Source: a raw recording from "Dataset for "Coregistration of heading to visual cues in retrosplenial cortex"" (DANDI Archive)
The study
The authors image calcium activity in posterior dysgranular retrosplenial cortex of awake, head-fixed mice in a round, air-floated chamber with visual cues on its wall, and ask how this cortex aligns the sense of heading with visual landmarks. Across the collection, local excitatory neurons or incoming axons are imaged while a motor, the mouse's paws or turning of the mouse itself changes heading.

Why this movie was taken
One of many recordings, not chosen for its content. Male mouse SKKS081 expresses GCaMP6s in excitatory neurons (Emx1-Cre; brighter when calcium rises with firing). A motor turns wall and floor around the mouse; the wall has one black cue on a noise pattern. First rotation block, lit according to the protocol. Full turns end at 11.3, 23.5, 36.8 and 49.6 s; cue position was not recorded. Left panel: two-photon fluorescence. Right panel: dF/F against each pixel's 25th percentile in the clip, black -19.5%, white +149%. 150 frames, 0.4 s apart (4 raw frames averaged; assumes 10 raw frames/s), 0 to 59.6 s; 2.18 µm pixels. Sideways motion is corrected; whole-field jumps may be focus shifts. The clip is an excerpt, cropped to the centre and downsampled.

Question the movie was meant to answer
Does activity of individual retrosplenial neurons vary with heading relative to the chamber as it turns, and if so, does it repeat across turns?

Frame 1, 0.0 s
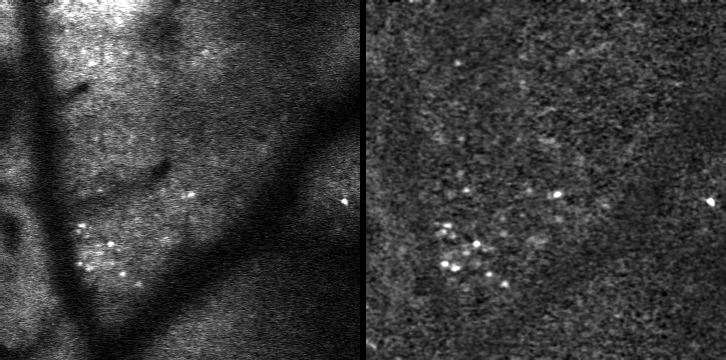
This is posterior dysgranular retrosplenial cortex in an awake mouse, where excitatory neurons carry GCaMP6s. Spikes let calcium in through voltage-gated channels, and the indicator brightens and then fades over a second or so, so each signal is a smoothed, lagging trace of firing. From other work, this cortex receives head-direction input through the anterior thalamus and hippocampal formation as well as visual input, and some of its cells fire at particular headings. Here the mouse's head stays still while the cue wall and floor turn, so vestibular head-turn signals should be largely absent, leaving visual motion, the landmark and the paws to drive any heading-related activity.

At the start, activity is sparse. About a dozen compact spots stand well above their own baseline, most of them clustered in the wedge of tissue between two large vessels, with one strong source beyond the wider vessel. The vessels are dark because they hold no indicator and blood absorbs light. The brightly fluorescent tissue along the upper part of the narrower vessel is nearly flat in dF/F, so it reflects resting fluorescence rather than firing. The spots measure roughly 9 to 15 µm across, the size of cortical cell bodies, so the cluster is probably a group of neighbouring neurons sharing input rather than one cell's dendrites in cross-section. Heading tuning can be judged only if they recur at the same phase of later turns.

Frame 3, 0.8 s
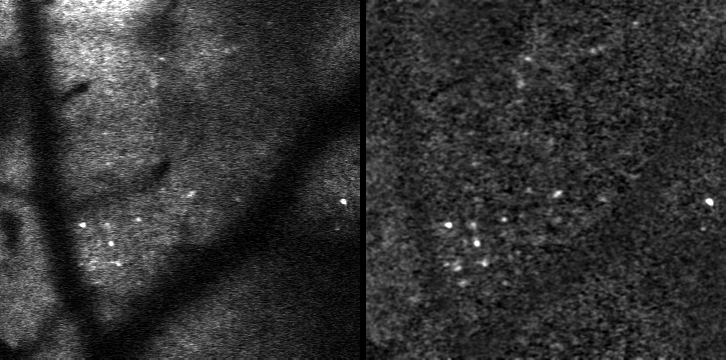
The active set within the wedge is turning over rather than rising or falling together. Two sources near the wedge's tip drop sharply by 0.4 s, and the pair beside the narrower vessel weakens. Meanwhile a source just above that pair brightens and stays up, and weaker neighbours to its right emerge. The central source and the one beyond the wide vessel stay strong, while the source midway between the vessels dims by 0.8 s. These separate time courses make a single cell's dendrites an unlikely source for the whole cluster, and suggest several neurons with different spike timing.

The quickest loss, to under half in 0.4 s, is brisk for GCaMP6s. The sources are soma-sized and the resting tissue around them keeps its texture from frame to frame, so the end of short bursts is a likelier cause than thin processes clearing calcium or a large focus jump. Faint spots also appear in the upper tissue. At roughly 30° per second, the chamber has turned only about 30°, so the turnover could reflect heading, visual motion or ongoing activity.

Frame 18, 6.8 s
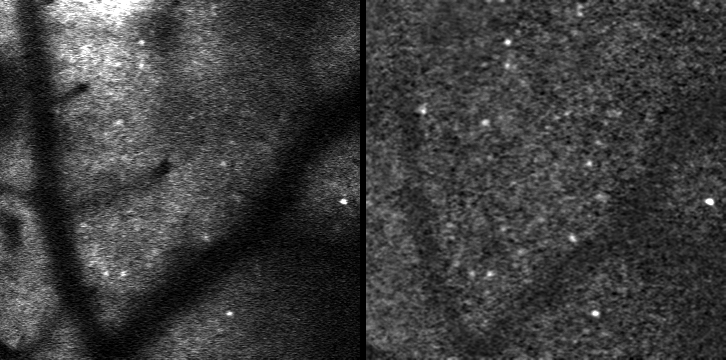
Over roughly the next half turn, activity passes from the initial cluster to other neurons scattered through the tissue. The cluster near the wedge's tip weakens by 1.6 s and is mostly gone by 2.8 s. A source just above the side-branch vessel peaks by 1.6 s, then fades. By 4.0 s another nearer the wide vessel is bright; it peaks at 4.4 s, when the chamber is about 140° from its starting heading, and then holds a plateau through 6.8 s. That plateau needs continued firing, because GCaMP6s would have decayed after a single burst. Below the wide vessel, one source is bright at 4.8 s, and its neighbour appears by 5.6 s and strengthens.

Such succession is what neurons preferring different headings would produce, but visual motion, paw movement or ongoing activity could do the same within one pass.

The source beyond the wide vessel stays active apart from a one-frame dip at 4.4 s, arguing against narrow tuning there. A faint, widespread dF/F rise at 6.8 s comes without a change in the resting tissue texture, so it is probably neuropil activity rather than a focus jump.

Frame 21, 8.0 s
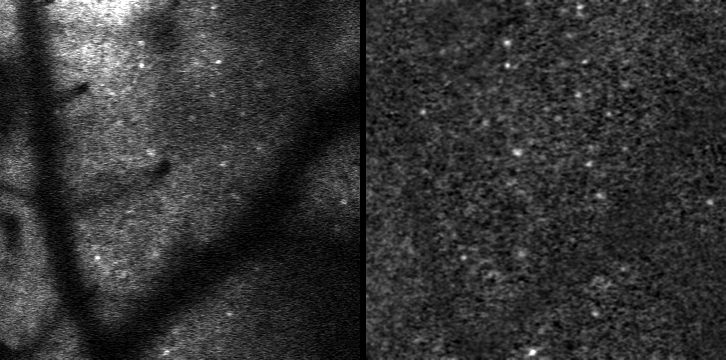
Activity is passing to another set of neurons, mainly in the upper wedge, while some of the strongest sources switch off. By 7.2 s, a source just above the tip of the side-branch vessel and two in the tissue toward the wide vessel have brightened. The first persists through 8.0 s, while one of the pair has almost faded. Below the wide vessel, the source active since 5.6 s fades from 7.2 s as another ignites farther down at 7.6 s, and the pair near the wedge tip fades.

The source beyond the wide vessel dips to about 60% of its usual dF/F at 8.0 s. One frame cannot show whether this is a pause in firing, so it says little about tuning after eight seconds of nearly continuous activity. Staggered onsets and losses favour separate firing over a single focus shift. The widespread rise was strongest at 6.8 to 7.2 s and has subsided, consistent with brief neuropil activity. With the first turn unfinished, heading tuning remains untested.

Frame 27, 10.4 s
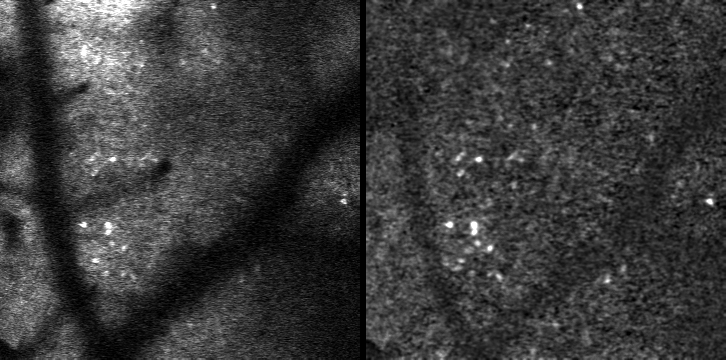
Just before the first turn ends, a local group in the lower wedge becomes active together. The earlier upper-wedge sources mostly fade, and activity is sparse by 9.2 s. A source above the side-branch vessel then brightens by 9.6 s, and two near the wedge tip also rise. Between 10.0 and 10.4 s, a tight group beside the narrower vessel jumps to high dF/F, along with several sources above the side branch.

This comes about 30° before the turn completes, in the same region as the opening cluster. At least four lower-wedge sources now rising sit at the positions of members of that cluster, so some of the same neurons have probably fired again as the chamber nears its starting heading, as heading-tuned cells would. Only part of the group matches, and the near-synchronous onset could also reflect a shared burst unrelated to heading.

The source beyond the wide vessel recovered by 8.4 s, so its loss at 8.0 s was a brief dip. It has now been active at almost every heading of one turn, which argues against narrow tuning there.

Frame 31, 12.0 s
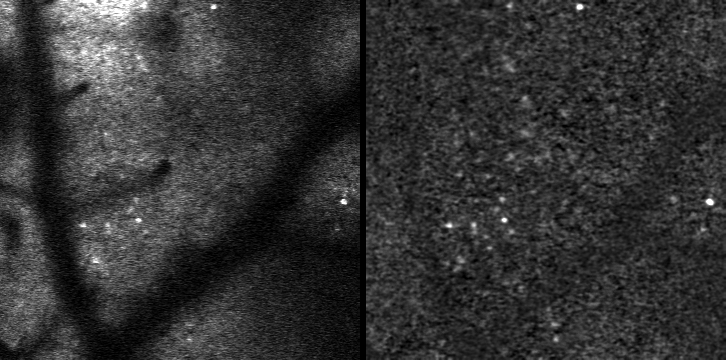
The lower-wedge burst is ending as the first turn finishes, and its members separate in time. The tight group beside the narrower vessel stays strong to 10.8 s, then most of it drops by 11.2 s. The sources above the side branch mostly fade too, while a trio nearer the wedge tip strengthens through 10.8 to 11.2 s before declining. By 11.6 s another source, farther from the narrower vessel, has come on, and it persists at 12.0 s. This staggering weakens the idea of one shared burst or one cell's dendrites filling together, and fits neurons firing in succession.

Two of the trio were also active in the opening cluster. They peak at 11.2 s, within a few degrees of the heading at which the movie began, which is what cells tuned to that heading would do, although one return could still be chance.

A neighbour of the steadily active source beyond the wide vessel is strong only at 10.8 to 11.2 s, so these adjacent cells have different activity. With only about 0.7 s of the second turn elapsed, other members of the opening cluster have not returned.

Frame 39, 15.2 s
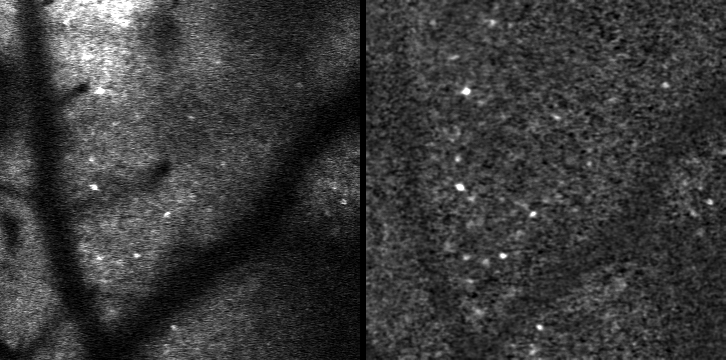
Activity leaves the lower wedge and passes through at least two further sets of neurons as the second turn proceeds from roughly 20° to 115°. The lower-wedge sources are still on at 12.4 s. By 13.2 s a pair between the two side branches, a row toward the wide vessel and two sources below the longer branch are bright. The pair separates, one member fading by 14.0 s while the other lasts, so they probably fire independently. The row stays on to 14.0 s and is largely gone by 14.8 s, as neighbours sharing input might. A strong source beside the short upper branch then appears and persists, joined at 15.2 s by others along the longer branch. One has a faint streak leading into it, suggesting a cell body with part of a dendrite or axon in the plane.

The strong source beyond the wide vessel weakens again. The wedge-tip members of the opening cluster, which fired once more as turn one closed, are silent at these headings, which fits a preference near the starting heading, although two passes are too few to exclude coincidence.

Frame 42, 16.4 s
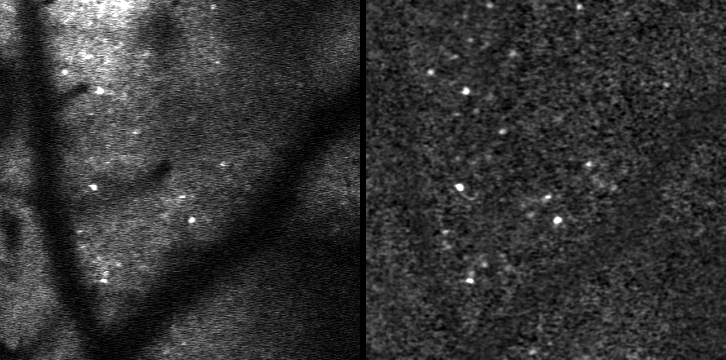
Activity shifts to a partly new set of neurons at about 115° to 150° of the second turn. Below the longer side branch, the source with the streak is still bright at 15.6 s but dims by 16.0 s, as a separate neighbour closer to the wide vessel jumps to high dF/F and stays up. A third nearby source rises from a faint signal at 15.6 s, and another toward the wide vessel peaks at 16.0 s. Activity beyond the wide vessel and below it falls away.

Many gains and losses coincide at 16.0 s, but the resting tissue texture does not change and the two strong sources beside the branches barely alter, so a change in firing is more likely than a focus shift. At 16.4 s, the lower one shows a thin curved tail, probably a dendrite or axon filling with calcium or entering focus.

The source peaking at 16.0 s toward the wide vessel sits at the position of the one that peaked at 4.4 s, and both peaks fall at about 137° from the starting heading. It is therefore a position-matched candidate for a heading repeat. The stronger new source below the longer branch, about 140 µm away, was silent at 4.4 s and is a different cell.

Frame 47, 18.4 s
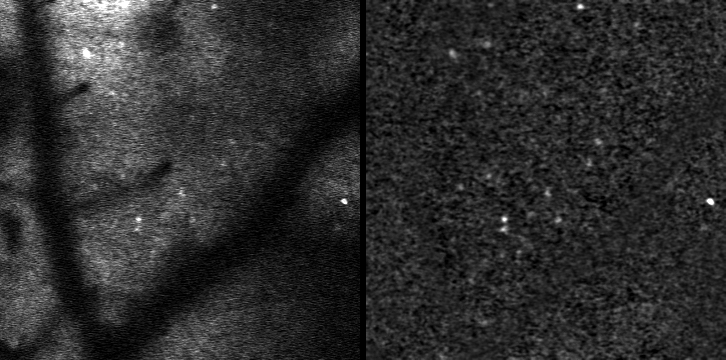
The set of neurons active around 150° of the second turn is shutting down, leaving sparser activity by about 210°. The losses are staggered: the source beside the short branch fades by 17.2 s, followed by the wedge-tip pair, while the one along the longer branch stays strong to 17.2 s and is nearly gone by 18.4 s. These graded declines fit calcium clearance and GCaMP6s decay after separate bursts better than one focus shift. The curved tail disappears by 16.8 s while its source stays bright, so it briefly filled or came into focus.

The strong source below the longer branch drops by 17.2 s but lingers faintly. The candidate repeat toward the wide vessel also declines slowly, holding a weak plateau past 200°, as it did more strongly in turn one.

Meanwhile, a close pair below the longer branch lights up together at 18.0 s, perhaps sharing input. Beyond the wide vessel, the same strong source rises again from 17.6 s. Its preceding silence falls at a phase when it was active in turn one, arguing against simple heading tuning.

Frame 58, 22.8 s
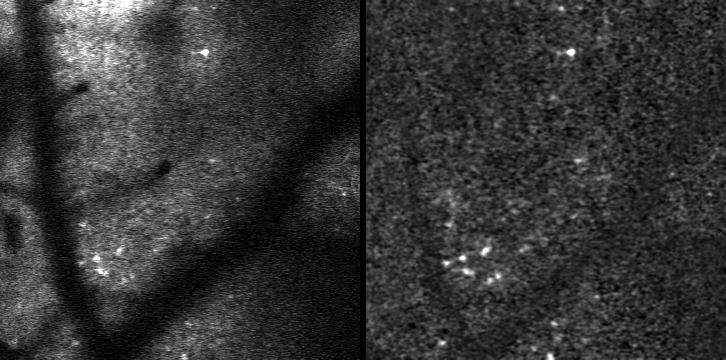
The lower wedge has become active together again about 15° before the second turn ends, close to the phase of its 10.0 to 10.4 s burst. This is good evidence for a heading-linked repeat, because several sources sit at the same positions as before: one beside the narrower vessel, near the tip, fired at the movie's start, at the end of turn one and again from 22.0 s, and about four others recur from turn one's burst. Roughly half of the group is new, and two passes could still coincide by chance. As then, the burst follows sparse activity: almost the whole field is quiet at 20.4 s, near 280°, two sources are on by 22.0 s, and several neighbours join by 22.8 s. The two early sources persist, favouring recruitment of neurons over a focus jump. In the upper tissue, a faint source at 22.0 s becomes intense by 22.8 s, with a short streak that is probably a neurite.

Below the longer branch, one member of the earlier pair fades while a new neighbour lights up and later outlasts its partner, so they fire separately. The strong source beyond the wide vessel is silenced by 20.0 s and has not returned at 22.8 s, when only a weak neighbour shows, unlike in turn one, so not everything repeats.

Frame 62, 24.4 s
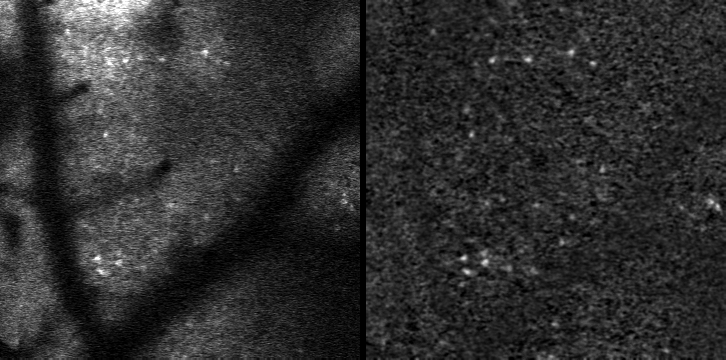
The lower-wedge burst is winding down as the second turn ends and the third begins, member by member, as it did after turn one. Most of the group has dimmed by 23.6 s, when one source alone stays intense. By 24.0 s a source just below it has rebrightened and a neighbour farther from the narrower vessel has come on, and this trio survives, weaker, about 25° into turn three. The source that outlasted turn one's burst, at 11.6 to 12.0 s, was a different one and is not active now, so the repeat concerns some members of the group and not the way it ends.

The intense upper-tissue source holds to 23.6 s and then fades over about a second, as after a burst. A neighbour comes on by 23.6 s, and two more sources line up with it at 24.4 s.

Beyond the wide vessel, several adjacent sources rise from 23.6 s, so activity there resumes near the turn boundary while sources below that vessel fade.

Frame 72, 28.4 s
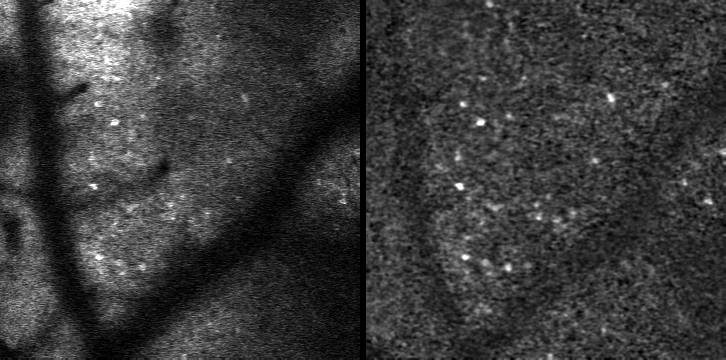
The third turn, from about 25° to 135°, recruits neurons in an order that resembles turn two by region but only partly by cell. The wedge trio and the upper row are nearly gone by 25.2 s, when two sources below the longer branch light up, near the phase when two appeared there at 13.2 s. They lie some 25 µm from those, so they are probably different neurons. One fades as its partner peaks at 25.6 to 26.4 s, so they fire separately. By 27.2 s two sources brighten near the short branch, but neither sits where the persistent source first seen at 14.8 s did.

The clearer match is the source along the longer branch. It is on from 25.6 s, near 65°, and sits at the position of the one active from 14.8 to 18.4 s, so probably the same neuron is firing again at overlapping headings, starting about 40° earlier.

The area beyond the wide vessel recovers when it was weakening in turn two. Several wedge sources return at 28.4 s, so activity there is not confined to the turn's end. The accompanying diffuse rise spares the vessels and leaves the resting texture unchanged, so it is probably neuropil activity.

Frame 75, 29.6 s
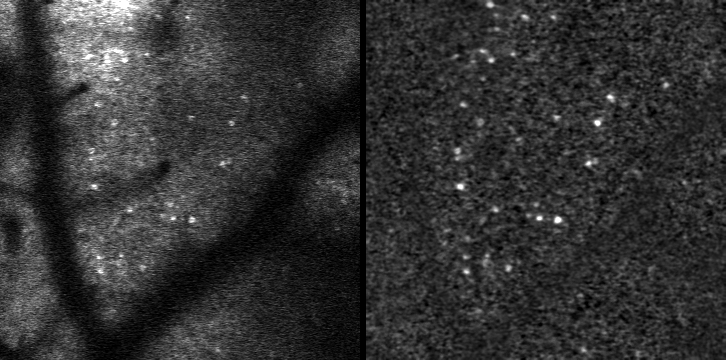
A set of neurons active in turn two is firing again at about 135° to 165° of turn three, strong support for heading-linked activity. Below the longer branch, a source toward the wide vessel jumps to high dF/F at 28.8 s and stays up, near 140°. It sits at the position of the source that jumped at 16.0 s, at almost the same phase. A second source, higher up and also toward the wide vessel, peaks at 29.2 s as it did at 4.4 and 16.0 s, its third appearance near 140 to 150°. Of 38 sources active around 16 s, 18 are active again here, about three times the number expected by chance. A neighbour beside the first strengthens more gradually through 29.6 s, so the two differ in firing.

The source along the longer branch stays strong while the one beside the short branch and the wedge-tip sources fade, and activity beyond the wide vessel falls away.

Several sources in the upper wedge toward the wide vessel also come on at 28.8 s and persist; one was last strong at 4.4 s, again near 140°. Sources already active largely persist and the resting texture is steady, so focus is an unlikely cause. Visual motion tied to the cue's position could produce the same repeat.

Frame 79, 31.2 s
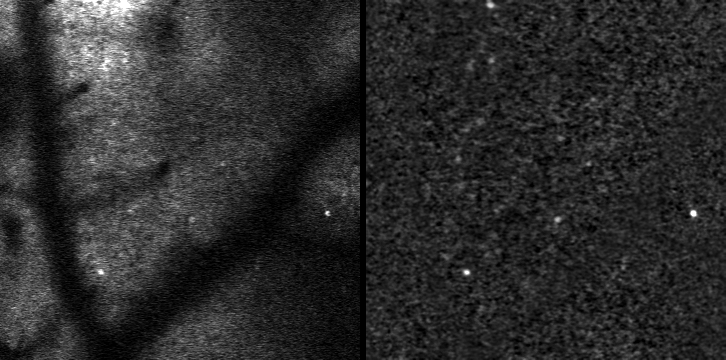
The neurons active near 150° of turn three are shutting down, leaving sparse activity by about 210°, as activity also thinned in turn two. The losses are staggered: the upper-wedge sources near the wide vessel dim by 30.0 to 30.4 s, while the source along the longer branch holds to 30.4 s and is gone by 31.2 s, close to its second-turn phase. The repeating source below that branch declines but lingers faintly, again as before. These graded losses fit GCaMP6s decay after firing stops better than a single focus shift.

Beyond the wide vessel, a source ignites at 30.8 s and strengthens, near 200°. It lies about 45 µm from the strong source that was active through turn one and rose at about 185° in turn two, so it is a different neuron and does not repeat that rise. The strong source itself faded by 29.6 s.

The match remains partial: one wedge-tip source intensifies at 30.8 s, a phase when its region was fading in turn two, and no paired onset appears below the longer branch.

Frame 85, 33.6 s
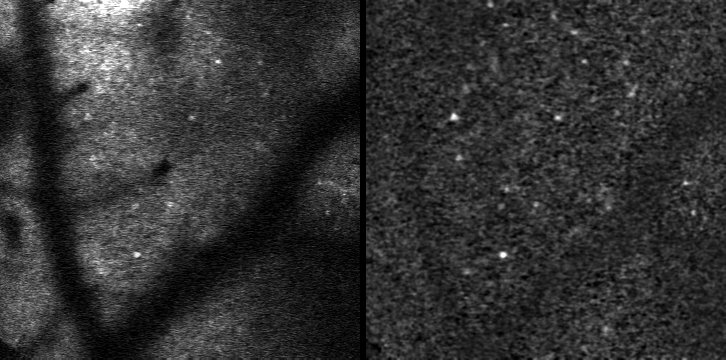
Activity is shifting from the few remaining sources into neurons in the upper tissue as turn three passes from about 210° to 275°. Just above the short branch, one source jumps at 31.6 s and fades from 32.4 s, while its neighbour rises at 32.0 s and outlasts it. These staggered time courses argue for separate firing rather than a shared parent cell or a single focus shift. Several more upper-tissue sources follow from 32.8 s, at roughly the phase of turn one's upper-wedge set at 7.2 to 8.4 s. One of them sits where a source peaked at 8.4 s, both times near 266°, but most of the set is different.

Beyond the wide vessel, the source that ignited at 30.8 s stays strong to 32.8 s and weakens through 33.6 s. Because it is not the source that rose in turn two, its activity from about 195° to 275° is a first appearance at these headings rather than a repeat.

In the wedge, the tip source dims, recovers at 32.8 s, then gives way to a neighbour that is intense by 33.6 s.

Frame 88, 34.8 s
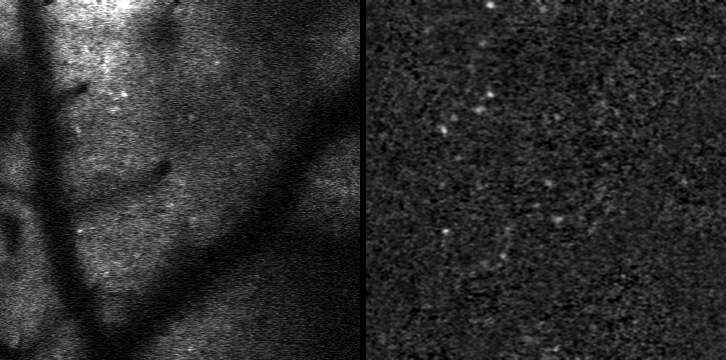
Activity is moving out of the upper tissue toward the wide vessel and into neurons around the short branch and lower wedge, as turn three passes from about 275° to 305°. Below the short branch, the strong source holds to 34.0 s and then fades, while a close neighbour appears at 34.4 s and outlasts it. Two more beside the branch tip jump at 34.8 s, so far in one frame. The opposite time courses of the close neighbours favour separate firing.

In the wedge, the intense source near the tip declines over 34.4 to 34.8 s, a graded loss that fits GCaMP6s decay. A source beside the narrower vessel comes on at 34.4 s and strengthens, and one below the longer branch peaks then. The first had a brief part in the opening cluster, but turn two was quieter before its burst, so this is not yet a return of the turn-end group.

Beyond the wide vessel, the last distinct source is lost by 34.4 s, near 295°. It is not the source that faded at about 265° in turn two, so the two losses do not bear on each other.

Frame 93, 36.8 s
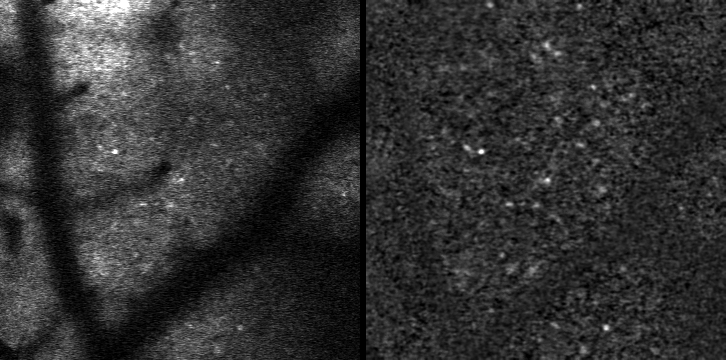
The third turn is ending without the strong lower-wedge burst seen before the first two boundaries, which weakens the case that the burst is reliably tied to heading. The source beside the narrower vessel, a possible early member, is nearly gone by 36.0 s, about 20° before the boundary. The wedge tip shows only a weak, diffuse rise at 36.8 s, perhaps neuropil or a delayed onset. Burst members may have failed to fire; the wedge's resting texture is as steady as before, so a large loss of focus is unlikely.

Activity moves elsewhere. The strong source near the short branch fades after 35.6 s, while in the upper wedge toward the wide vessel one source peaks at 35.6 s and a neighbour at 36.4 s, so they probably fire separately. A source between the side branches jumps at 36.4 s and persists as its neighbour strengthens. It lies about 18 µm from the one active there at 10.4 s, so it is probably a neighbouring neuron rather than a repeat. Below the wide vessel, another source builds from 36.0 s and stays bright.

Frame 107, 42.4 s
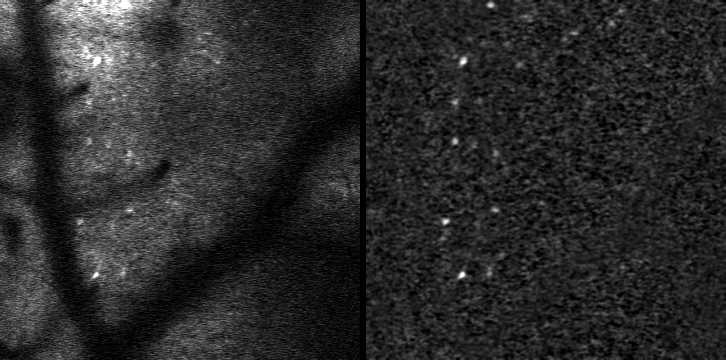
Turn four, from 0° to about 155°, recruits neurons first across the upper tissue and then along the narrower vessel, matching earlier turns only in part. At 37.6 s, near 20°, many upper-tissue sources brighten together. They recall turn three's upper row at a similar phase, but some remain on near 80°, much longer than before. One wedge source beside the narrower vessel is intense at 37.6 s and nearly lost by 38.8 s. It was not a member of the earlier turn-end bursts, so it does not restore them.

Activity is sparse at 39.6 s. Sources above the longer branch and in the wedge are strong at 40.4 s, then fade as others near the narrower vessel ignite. The two repeating sources toward the wide vessel, expected near 140°, are absent or barely above background at 41.6 and 42.4 s. The resting texture on that side is unchanged, so they probably failed to fire rather than left focus, and their heading-linked recurrence is unreliable. The failure is not general: at least two upper-tissue sources fire at about 130°, close to the phase at which they fired at 16.0 s.

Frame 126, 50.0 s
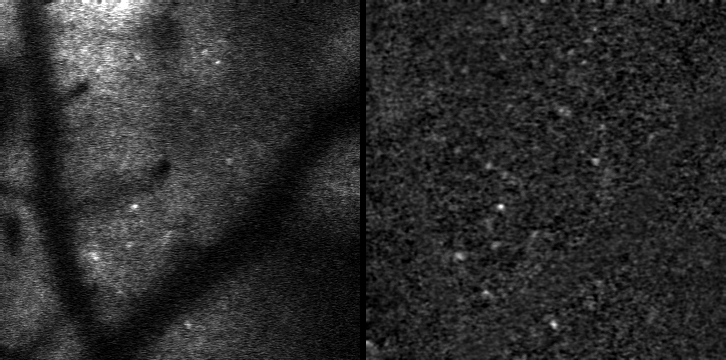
Over the rest of turn four, activity moves off the narrower vessel, through the wedge below the longer branch, and then to scattered neurons. By 43.6 s, near 190°, most sources along the vessel are lost while a string brightens across the wedge; the source at the longer branch's tip then becomes intense by 44.8 s. The field is sparse from 46.0 s, near 260°, almost until the boundary. That is close to turn two's quietest moment at 20.4 s, near 280°, but later than turn three's at about 205°. One wedge source stays on from 43.6 to 47.6 s, so the surrounding turnover is unlikely to be all focus, and its response spans over 100°.

An upper-tissue source strengthens from faint to intense by 47.6 s and fades by 50.0 s. Below the longer branch, a source active early in turn three becomes intense at 49.2 s.

The lower wedge is only weakly active at 48.8 s, about 20° before the boundary, so the turn-end burst again fails to repeat. A few wedge sources are brighter just after it, perhaps a shifted phase. The strong source beyond the wide vessel is on only briefly and weakly, at 45.2 to 45.6 s.

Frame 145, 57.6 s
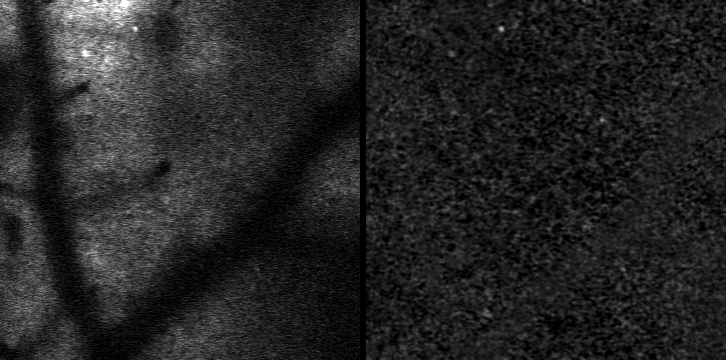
Early in turn five, firing passes from a small group below the longer branch to a widespread set of neurons, then falls nearly silent. The source already bright there at 50.0 s is one of a row of three by 51.2 s. It then fades while the far member stays bright to 53.6 s, so these are probably separate neurons. A source near the wide vessel stays strong from 51.2 to 52.4 s.

At 55.2 s, about 135° from the starting heading, sources across the wedge and upper tissue are active together. They include a strong one below the longer branch toward the wide vessel, at the position of the source that fired near 140° in turns two and three. It is on from 54.0 to 56.4 s, so the repeat missed in turn four returns at the expected phase. The other repeating source, higher up, is only weak. Six upper-tissue and wedge sources active at a similar phase of turn four are also active again, more than twice the number expected by chance. Most fade by 56.4 s, some lingering faintly as calcium clears, and the field is nearly quiet at 57.6 s, near 205°.

That lull falls at the same phase as turn three's, but such broad gain and loss could also reflect a shared change in network state.

